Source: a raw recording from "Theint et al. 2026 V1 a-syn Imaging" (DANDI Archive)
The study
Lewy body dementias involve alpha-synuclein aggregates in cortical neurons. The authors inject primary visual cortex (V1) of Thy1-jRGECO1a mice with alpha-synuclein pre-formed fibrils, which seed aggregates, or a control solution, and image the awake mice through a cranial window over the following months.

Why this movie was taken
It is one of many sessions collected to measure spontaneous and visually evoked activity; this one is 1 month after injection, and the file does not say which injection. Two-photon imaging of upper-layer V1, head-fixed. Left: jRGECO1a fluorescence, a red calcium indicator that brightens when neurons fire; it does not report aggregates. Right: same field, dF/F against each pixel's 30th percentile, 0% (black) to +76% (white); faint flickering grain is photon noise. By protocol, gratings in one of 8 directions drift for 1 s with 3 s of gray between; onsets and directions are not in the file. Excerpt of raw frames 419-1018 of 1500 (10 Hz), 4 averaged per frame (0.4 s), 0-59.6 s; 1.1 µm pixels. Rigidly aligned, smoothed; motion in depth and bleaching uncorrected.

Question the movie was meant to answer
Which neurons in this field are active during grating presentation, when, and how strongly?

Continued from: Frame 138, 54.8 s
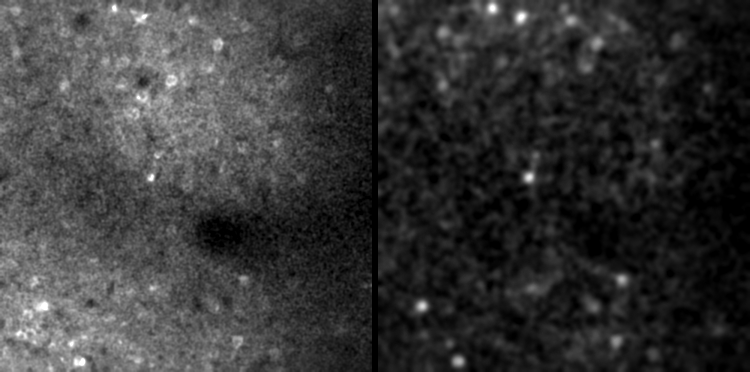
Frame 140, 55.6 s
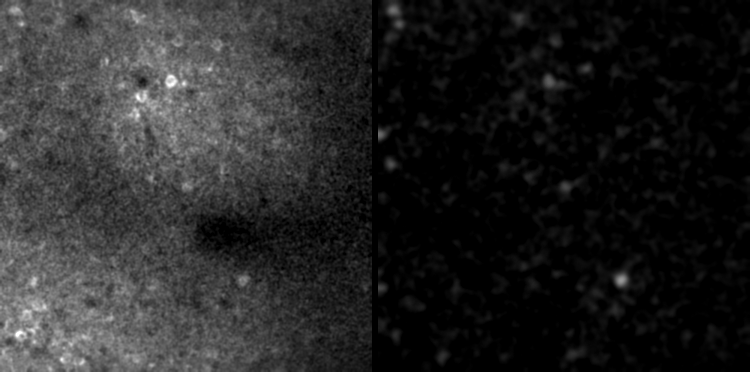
The patch drops from the off-cycle rise into near-silence, with one neuron still clearly active. Neuropil falls to near baseline within 0.4 s and stays there at 55.6 s, so the rise lasted about 0.8 s. That is similar to several on-cycle rises, so duration alone does not separate visual from spontaneous events here; its timing, about 1.5 s after the expected response, is what points to spontaneous or arousal-related input.

The top-edge and lower-left cells fade with the neuropil. The compact soma with its process dims by 55.2 s and is almost gone from the raw image by 55.6 s; clearance can explain this, though loss of focus could contribute. A soma nearby, above the vessel shadow, emerges as it fades, again hinting at a depth shift.

A soma below the shadow dims slightly at 55.2 s, then strengthens by 55.6 s against silent neuropil, probably firing again. The ring 30 µm from the dark spot is about 25% above its own baseline, so it is probably firing modestly rather than simply having a bright resting signal.

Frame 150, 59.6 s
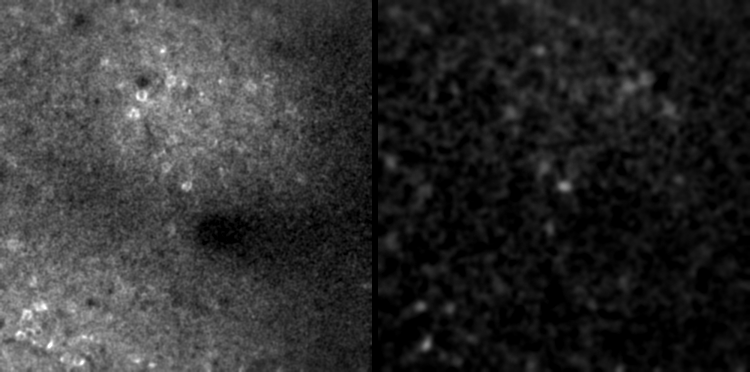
The patch moves through an off-cycle shared event, one neuron's on-cycle burst and a weaker diffuse rise. At 56.0 s the neuron touching the small dark spot and its lower neighbour fire together, while the ring 30 µm from the spot has gone dim. By 56.4 s neuropil is up about 7% as a top upper-field soma and a bottom-edge neuron saturate; this is a second bottom-edge cell, beside the silent grating candidate. The upper cells largely fade by 56.8 s while this cell holds and a lower-left soma joins.

That lower-left soma saturates at 57.2-57.6 s as neuropil collapses below baseline, and is a dim ring by 58.4 s. It is the neuron that saturated at 25.2-25.6 s, exactly 32 s or eight grating cycles earlier, with no comparable burst between, though it rose more weakly at 40.8 s. It therefore looks like a sharply tuned neuron firing to one grating direction, without needing a shared neuropil rise.

After near-silence through 58.8 s, neuropil rises by 59.6 s with a soma above the vessel shadow and a few lower-left cells. This and the 56.4 s event fall before the expected response times, so they probably reflect arousal or spontaneous input.

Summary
Upper-layer V1 neurons, mostly excitatory, fire in small, changing groups on top of brief patch-wide rises in neuropil calcium. Spikes admit calcium, jRGECO1a brightens, and clearance dims it within about half a second; in other Thy1-jRGECO1a mice the half-decay is 110-180 ms [PMC6181368]. The neuron touching the small dark spot, probably a vessel cross-section, shows this best: its soma fills with signal during bursts (0.0, 31.2-32.4, 43.2-43.6 s) and returns to a ring between them. A second neuron about 30 µm from the spot does the same at 16.4-16.8, 35.2-35.6 and 45.6 s.

The strongest shared rises, roughly 10-15%, came near 0.8-1.6, 12.8, 16.8-17.2, 32.8-33.2, 45.2 and 48.8-49.2 s, all on a 4 s cycle. Weaker ones fell both on it (5.2, 21.2, 24.8, 29.6, 53.2 s) and off it (8.0, 31.2, 39.6, 44.4, 54.8, 56.4 s). Near-silence often followed, as at 6.4, 10.8, 36.0 and 51.6 s. Depth shifts may distort some changes. No lasting trend in activity was evident.

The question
The movie answers this in good part. Activity patterns across about 170 active spots, with the neuropil signal removed, resemble each other best 32 s apart, then 16 s apart, far beyond shuffled data. The repeats peak every 4 s, near 1.2-1.6, 5.2-5.6, 9.2-9.6 s and so on, so grating responses probably fall there. A bottom-edge neuron responded in 11 of 15 cycles and a lower-field soma in about 10. A larger ensemble fired at 1.2-1.6 and 33.2-33.6 s, and another at 17.2-17.6 and 49.2-49.6 s. A lower-left neuron saturated only at 25.2-25.6 and 57.2-57.6 s.

The strongest cells near the dark spot are not simply grating-driven: the spot-touching neuron is weakest just when the ensemble responds, and its 30 µm neighbour shows no preference. Saturated cells rose at least 76%; most others less.

Grating onsets and directions remain inferred. Movement locked to the stimulus could contribute, and cells in the vessel shadow may be missed. The stimulus log, running records and more trials are needed.

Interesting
1. The population pattern repeats after 32 s, the time for eight gratings, and more weakly after 16 s. This would follow if the directions come in a fixed order, with opposite directions 16 s apart and partly shared orientation-tuned cells. Confidence is high for the repeat and moderate for the cause. Align all 1500 frames to the stimulus log.

2. The spot-touching neuron tends to fire about 0.8 s before neuropil rises (0.0, 31.2-32.4, 48.0 s) and falls silent during them. It may follow arousal or be suppressed by gratings; it need not drive the patch. Confidence is moderate for the timing and low for the cause. Compare neuropil-corrected, unaveraged traces with pupil and running, then stimulate this cell alone.

3. Thin processes brightened with active somata (25.6, 31.2, 54.8 s), probably dendrites invaded by somatic spikes. Confidence is moderate, because depth shifts could reveal them. Faster volumetric imaging with sparse labelling would establish continuity and timing, and could compare dendritic signals between fibril and control mice.

